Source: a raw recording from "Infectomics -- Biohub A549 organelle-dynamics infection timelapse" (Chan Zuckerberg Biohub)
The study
Live human A549 lung adenocarcinoma cells are filmed on Mantis, a combined label-free and light-sheet fluorescence microscope, to follow organelles during infection. With this marker there are 45 fields with Zika virus (MOI 5, five wells) and 9 uninfected fields (one well).

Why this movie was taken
It is one of the Zika fields, part of a systematic collection and not chosen for what it shows. Left panel, fluorescence: green is SEC61B (endoplasmic reticulum), magenta is pAL17 (viral infection reporter). From general knowledge, not the record, sensors of this kind are anchored in the ER and move to the nucleus once cut by the viral protease. Right panel: label-free phase of the same field, one plane. There are 57 frames, 30 min apart, from 5 h to 33 h after infection (taking the archive's hours post perturbation as the first frame); 0.260 µm per pixel. Nine frames are empty and shown black. Fluorescence is a projection that may not span the full cell depth, reduced in size, with gamma 0.7 and fixed contrast; the brightest parts can saturate. Bleaching, drift and focus are uncorrected. Fields of one well can overlap.

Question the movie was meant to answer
Do the ER marker, the infection reporter and the cells' appearance change over time after Zika virus is added, and if so when and in which cells?

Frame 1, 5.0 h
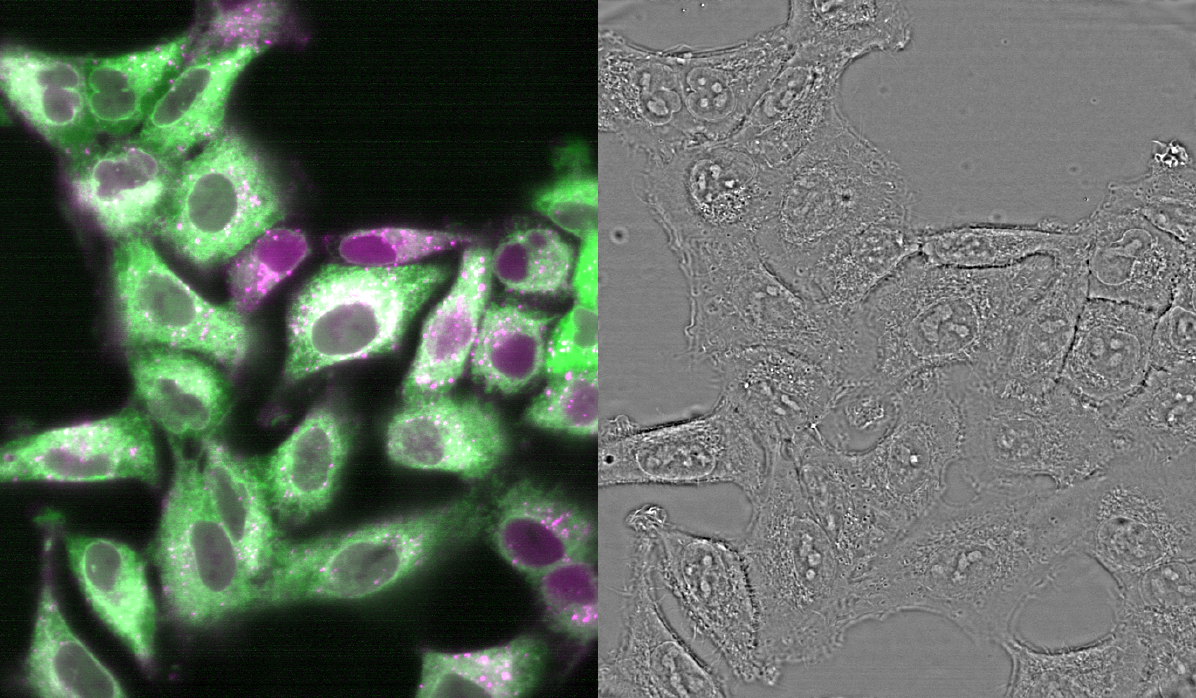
These A549 cells carry their ER as one continuous membrane system, from the nuclear envelope through dense perinuclear sheets to a peripheral network. SEC61B, a subunit of the translocon that passes new proteins into the ER, marks it here as a rim around each nucleus and a meshwork thinning toward the cell edge. Zika depends on this organelle: in other work, its polyprotein is made and cut at ER membranes, which the virus then remodels into replication compartments. The pAL17 reporter probably sits on the same membranes until NS2B-NS3 protease frees it to enter the nucleus, so the experiment asks when each cell makes that switch and whether its ER reorganises.

At 5 h most cells look healthy: they are spread and attached, with clear nucleoli in phase and no widespread rounding. Reporter is already unequal, however. Most nuclei hold little, while about half a dozen, several in neighbouring pairs, are clearly filled. Five hours is early for much protease activity, so these may reflect uncut reporter leaking in or uneven expression rather than infection; two of them also have little SEC61B. Reporter puncta in the cytoplasm of many cells are possibly lysosomes or aggregates. These nuclei set the baseline that later increases must exceed.

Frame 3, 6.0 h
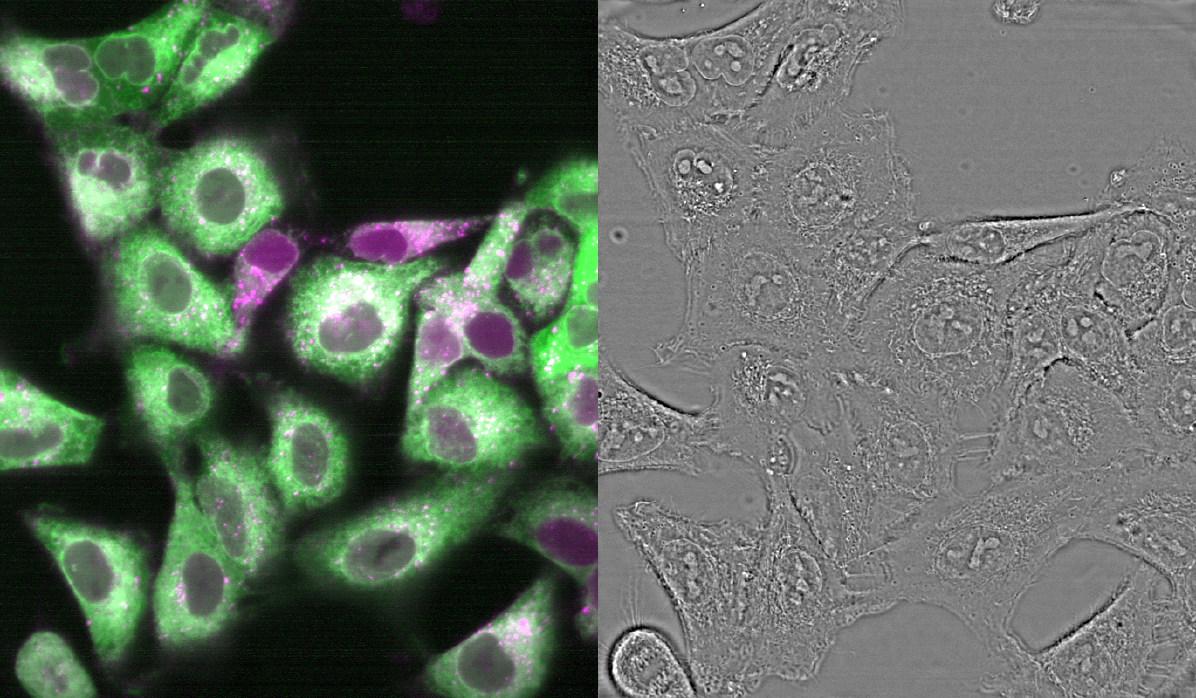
The cells are still behaving like ordinary motile epithelial cells, with no visible sign that the virus has taken over. Over the hour they crawl and change shape: the cell at the left edge pulls its leading end back, a central SEC61B-rich cell loses its tail and becomes rounder in outline, and an elongated cell slides against its reporter-filled neighbour. This probably reflects normal actin-driven protrusion and retraction.

One cell in the lower left corner, spread with a clear nucleus at 5.0 h, is a smooth, refractile oval at 6.0 h, and its SEC61B fills the body without an obvious nuclear rim. Rounding this fast with a smooth edge suggests entry into mitosis, when the envelope breaks down and merges with the ER, though early detachment is not excluded.

The same nuclei hold reporter as before and no other clearly fills, so protease activity is still not evident. Puncta over some nuclei probably lie above or below them in the projection.

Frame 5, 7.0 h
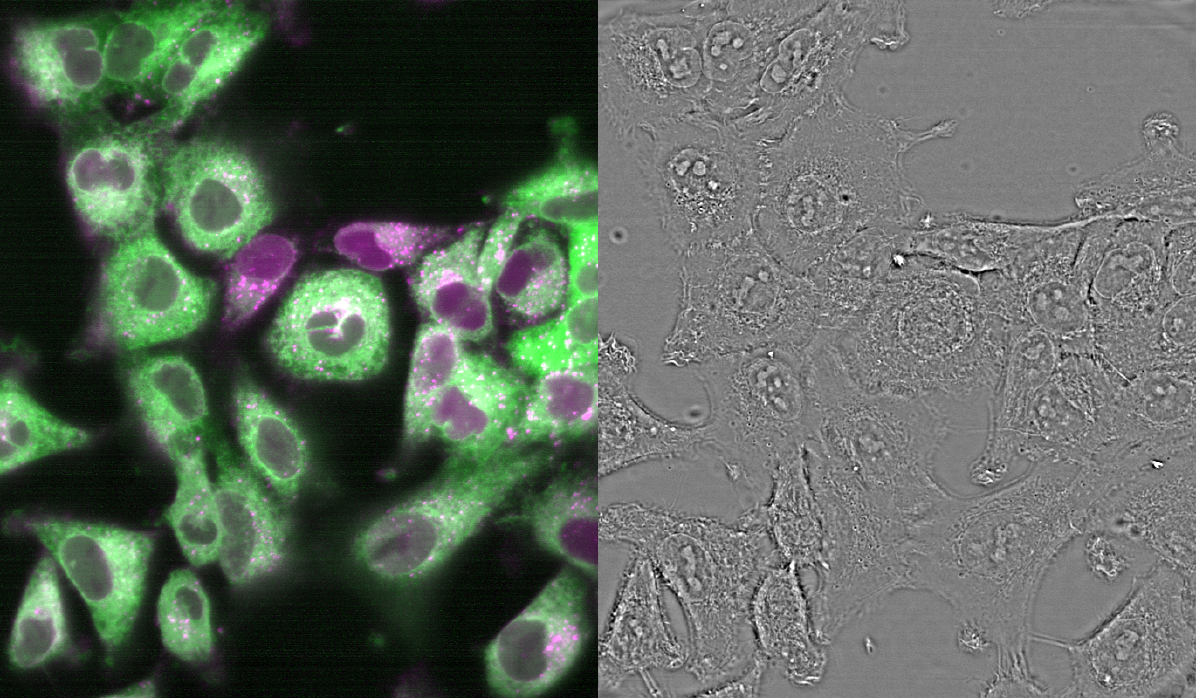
The A549 cells are still dividing, so infection has not visibly halted the cell cycle here. The refractile cell in the lower left has flattened and regained a nuclear rim, with a probable sister at the field edge, supporting mitosis over early detachment. Nearby, a spread cell contracts by 6.5 h, with SEC61B kept out of a dark central area that is probably the chromosomes and spindle. By 7.0 h two small cells occupy its place, each with a new nucleus.

The central cell may be next: SEC61B and reporter-positive membrane cuts deeply into its nucleus, and its nucleoli become hard to discern in phase. In late prophase, microtubule forces are known to indent the envelope this way. Its earlier rounding may therefore have been mitotic preparation, not motility; simple nuclear folding remains possible.

In the right-hand cluster, one increasingly notched nucleus appears richer in reporter. Cleavage is possible, but less overlying ER could look similar.

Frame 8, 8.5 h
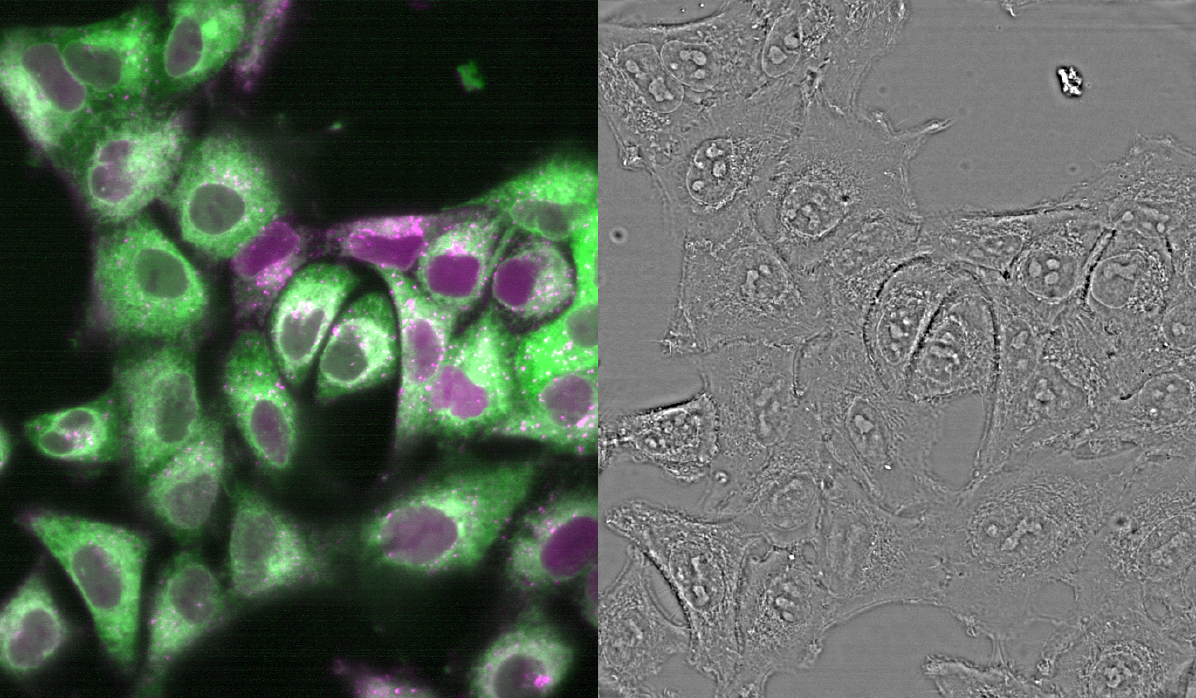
The central cell completes the division its indented nucleus suggested, so that shape was late prophase rather than simple folding. At 7.5 h it is round and refractile, with SEC61B excluded from a small central region probably holding condensed chromosomes. By 8.0 h two daughters lie side by side, each with ER around a small nucleus, and by 8.5 h they are flattening as the nuclei enlarge. A cell at the left edge also rounds and divides over this interval. The sisters born near 7 h have spread and their nuclei have grown, as expected when envelopes expand with ER membrane and chromatin decondenses.

The central daughters inherit reporter puncta, which gather beside their nuclei, but the nuclei stay poor in reporter, so mitotic mixing did not create a false positive here. The notched nucleus in the right-hand cluster stays brighter through 8.0 and 8.5 h, making a real rise more plausible. Overlying ER is also shifting, so cleavage remains unproven.

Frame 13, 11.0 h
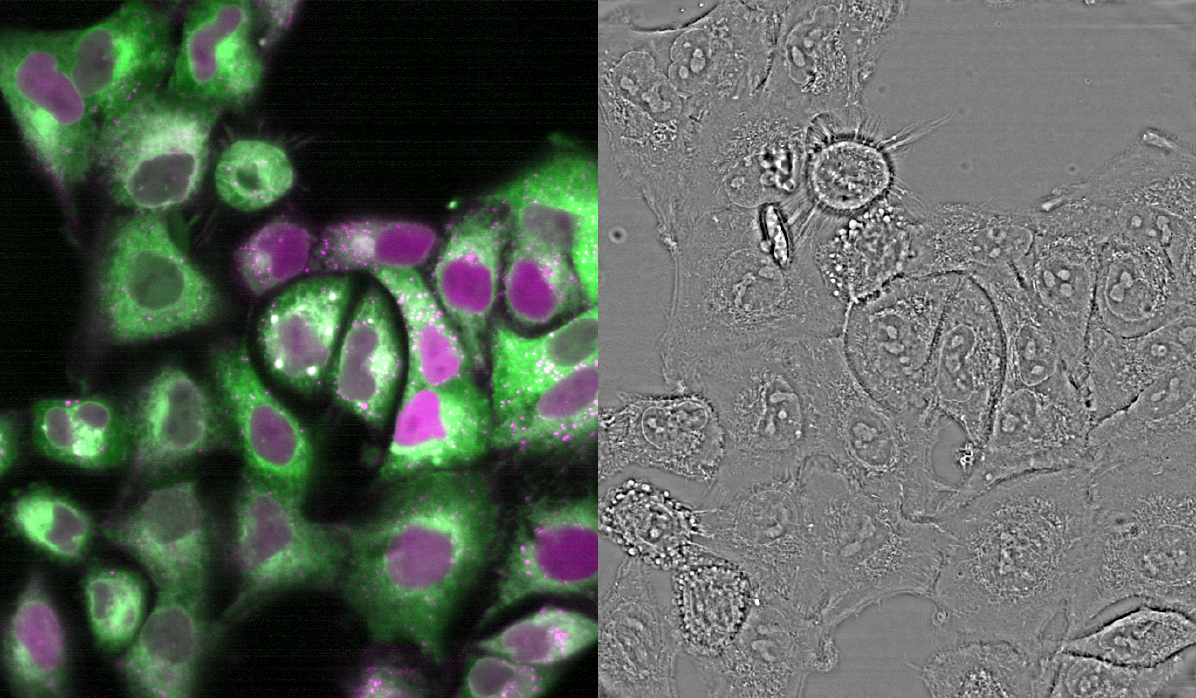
One neighbouring pair in the right-hand cluster now gives the best evidence of reporter cleavage so far, and it is not alone. The notched nucleus and the one above it gain reporter at every recorded step and are nearly twice as bright at 11.0 h as at 8.5 h, while overall signal fades. The lower-left corner nucleus also nearly doubles, and nuclei of an upper-left and a top cell rise too. Filled nuclei in uninfected fields do not brighten over the same hours, so NS2B-NS3 activity is now likelier than leaky reporter. All these cells stay spread, with nucleoli visible, so any switch precedes obvious damage. The top cell's nucleus folds around a dense SEC61B patch from about 10.5 h, while it is still filling, so ER gathering may begin together with cleavage.

Division continues elsewhere: a lower-left and a lower-right cell are round at 9.5 h and paired daughters by 10.0 h, while an upper cell is round at 11.0 h, held by retraction fibres with SEC61B excluded from its centre. The lower-left daughters bleb heavily from 10.5 h, probably from cortical contraction during respreading; their nuclei remain rimmed.

In one central daughter, compact foci carrying both markers appear by 10.0 h and number about four by 11.0 h. Similar bright bodies appear in the recently divided left-edge cell. They may be condensed ER, aggregates or lysosomes; viral compartments cannot be inferred.

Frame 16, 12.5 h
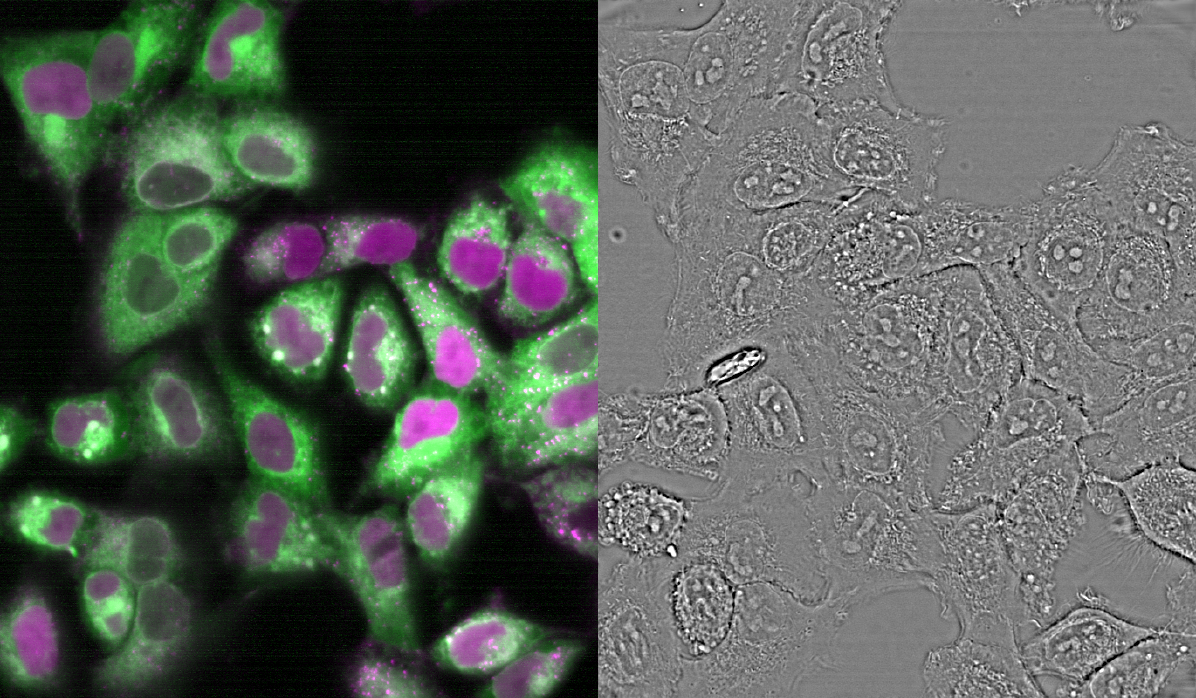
Division now reveals how the reporter behaves: the nuclear pool is mobile and needs an intact envelope. The large reporter-positive cell below the right-hand cluster contracts by 11.5 h, and its chromosome-containing centre becomes poor in reporter. By 12.0 h it is two daughters, and by 12.5 h both nuclei hold reporter again, probably by re-import once their envelopes reseal. A strongly filled cell at the right edge loses its nuclear signal by 12.0 h and is contracted, on retraction fibres, by 12.5 h, suggesting mitotic entry. Such falls and refills need not mean protease stopping or starting, and strong nuclear reporter does not bar mitosis.

The cluster's bright pair stays filled without entering mitosis. The central daughters' nuclei look slightly richer, possibly early accumulation, and their dual-marker foci persist.

ER is already gathering beside several nuclei. Dense SEC61B fills a hollow in the top cell's nucleus and lies beside the nuclei of the left-edge daughter and an upper lower-left daughter, and the right central daughter's nucleus bends around such a region. In recently divided cells, ER crowding at the centrosome could look the same; the top cell was not seen to divide, so early viral remodelling is more plausible there.

The upper round cell divides by 11.5 h and its daughters spread. The lower-left daughters still bleb about two hours on, making simple respreading less convincing and stress more plausible.

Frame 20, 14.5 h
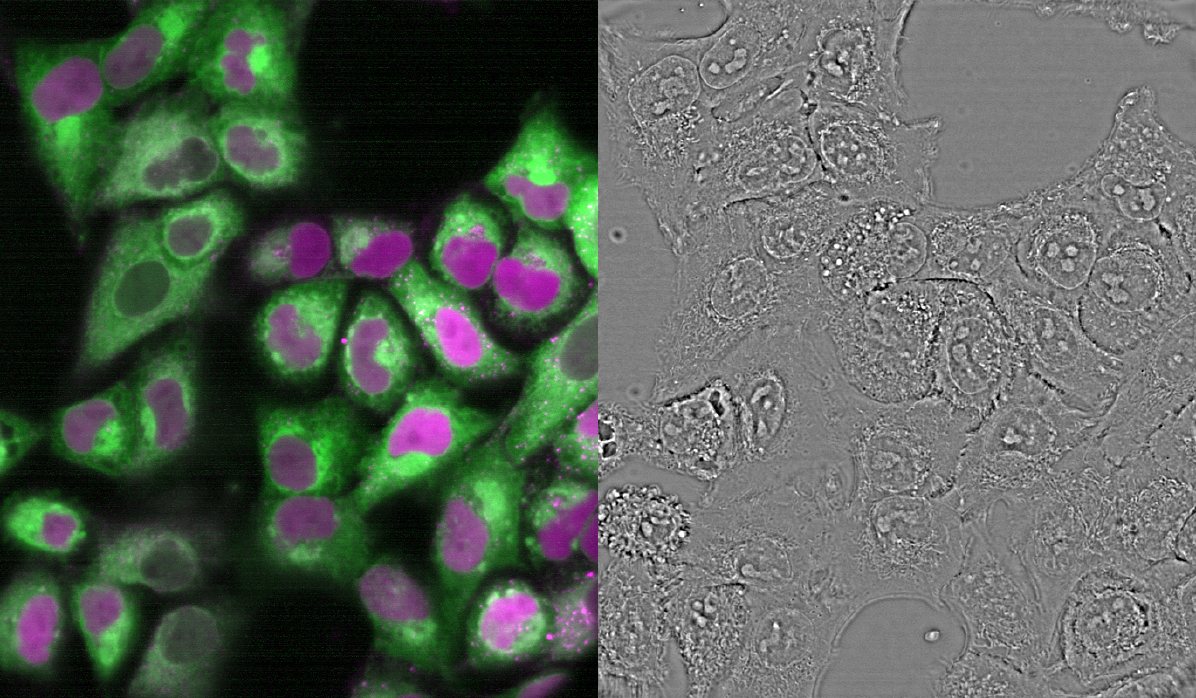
A wider set of A549 cells now gathers ER beside the nucleus and bends it. The left-central oval nucleus grows a concave side packed with SEC61B from 13.5 h, and the upper-right nucleus becomes lobed around a similar mass. In other work, Zika replication factories gather there and indent nuclei this way, so early remodelling is plausible; centrosome position or ordinary shape change could do the same.

The left-central nucleus and two upper nuclei that were reporter-poor fill progressively over these two hours, consistent with spreading cleavage. The left pair near mid-height and two lower-left cells stay poor.

The right-edge cell did divide, and its daughters' nuclei refill by 14.0 h, supporting re-import. A lower-right cell contracts and blebs at 13.5 h, yet its nucleus keeps reporter and it begins to flatten again, so this is not mitosis. One lower-left daughter now respreads while its sister still blebs, so stress is convincing only for the sister. The central daughters' dual-marker foci largely disappear, arguing against stable aggregates.

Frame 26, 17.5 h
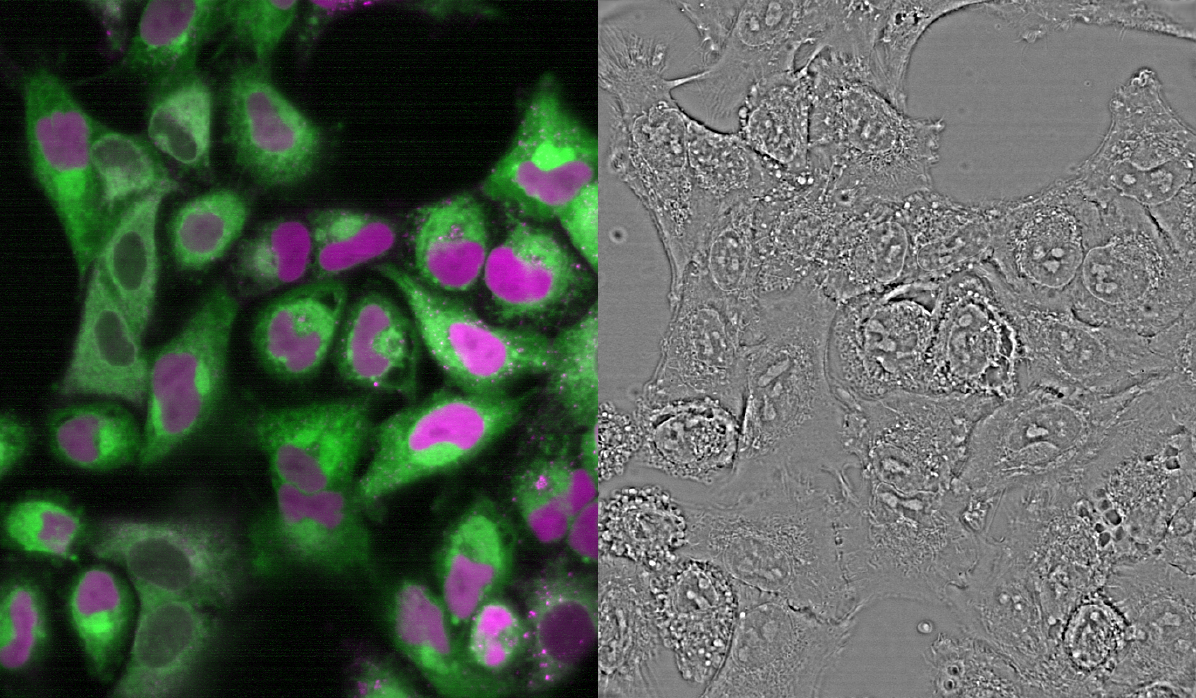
The cells are diverging: reporter-poor cells keep dividing, while several reporter-filled ones show persistent perinuclear remodelling. The larger left mid-height cell rounds on retraction fibres at 15.5 h, is two daughters by 16.0 h and has respread by 17.0 h; an upper-left cell follows, with paired daughters at 17.0 h. Both sets of daughter nuclei stay reporter-poor, so these cells are probably uninfected or at an earlier stage, although reporter-filled cells divided earlier too.

In the central daughters, SEC61B packs into a dense, partly hollow mass that the nuclei curve around; the left nucleus becomes deeply notched over this interval. The right nucleus has been bent around ER since about 9.5–10.5 h, soon after its birth, so its hollow may have begun as ordinary centrosomal crowding. Persistence for hours still favours a stable juxtanuclear compartment, probably viral remodelling.

The left central daughter also vacuolates. From 15.0–15.5 h a smooth phase crescent opens between its nucleus and edge, coinciding with a SEC61B-poor space crossed by thin SEC61B strands, and by 17.5 h smaller clefts appear in its sister. The strongly reporter-filled lower-right cell shrinks, and large clear vacuoles appear near the lobed, reporter-filled nuclei at the right edge. In other work, Zika causes ER-derived vacuolation and death, but the vacuoles' origin is unresolved here.

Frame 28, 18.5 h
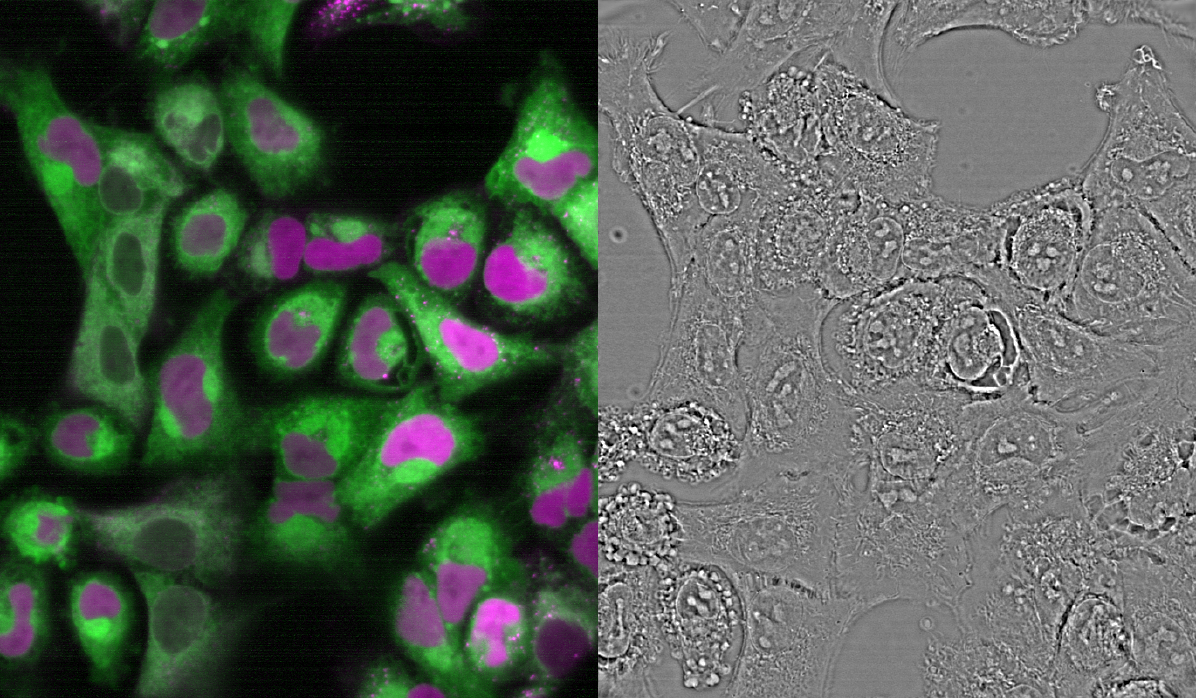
Reporter-filled cells are packing ER into tighter juxtanuclear masses that reshape their nuclei. Below the right-hand cluster, one strongly filled nucleus changes from oval to kidney-shaped by 18.5 h as a compact SEC61B-rich body settles into its hollow. This resembles the central daughters' notches, making viral ER remodelling more plausible, though centrosomal crowding remains possible.

Vacuolation passes from one central daughter to the other. The left daughter's phase crescent shrinks at 18.0 h and is gone by 18.5 h, while in the right daughter signal-poor spaces edged by thin SEC61B-positive strands enlarge beside the ER mass, matching smooth crescents in phase. They could be swollen ER, or other vacuoles squeezing ER-containing cytoplasm between them. Its nucleus keeps reporter, so the envelope still retains it.

The lower-right cell that shrank partly flattens again, so that contraction was not terminal. One of the upper-left daughters born at 17.0 h blebs instead of spreading smoothly, and its reporter-poor nucleus is deeply cleft. So soon after division, imperfect nuclear re-formation or stressed respreading is likelier than a new prophase. The nearby left-hand nuclei remain poor in reporter, so infection readout is still unequal between neighbours.

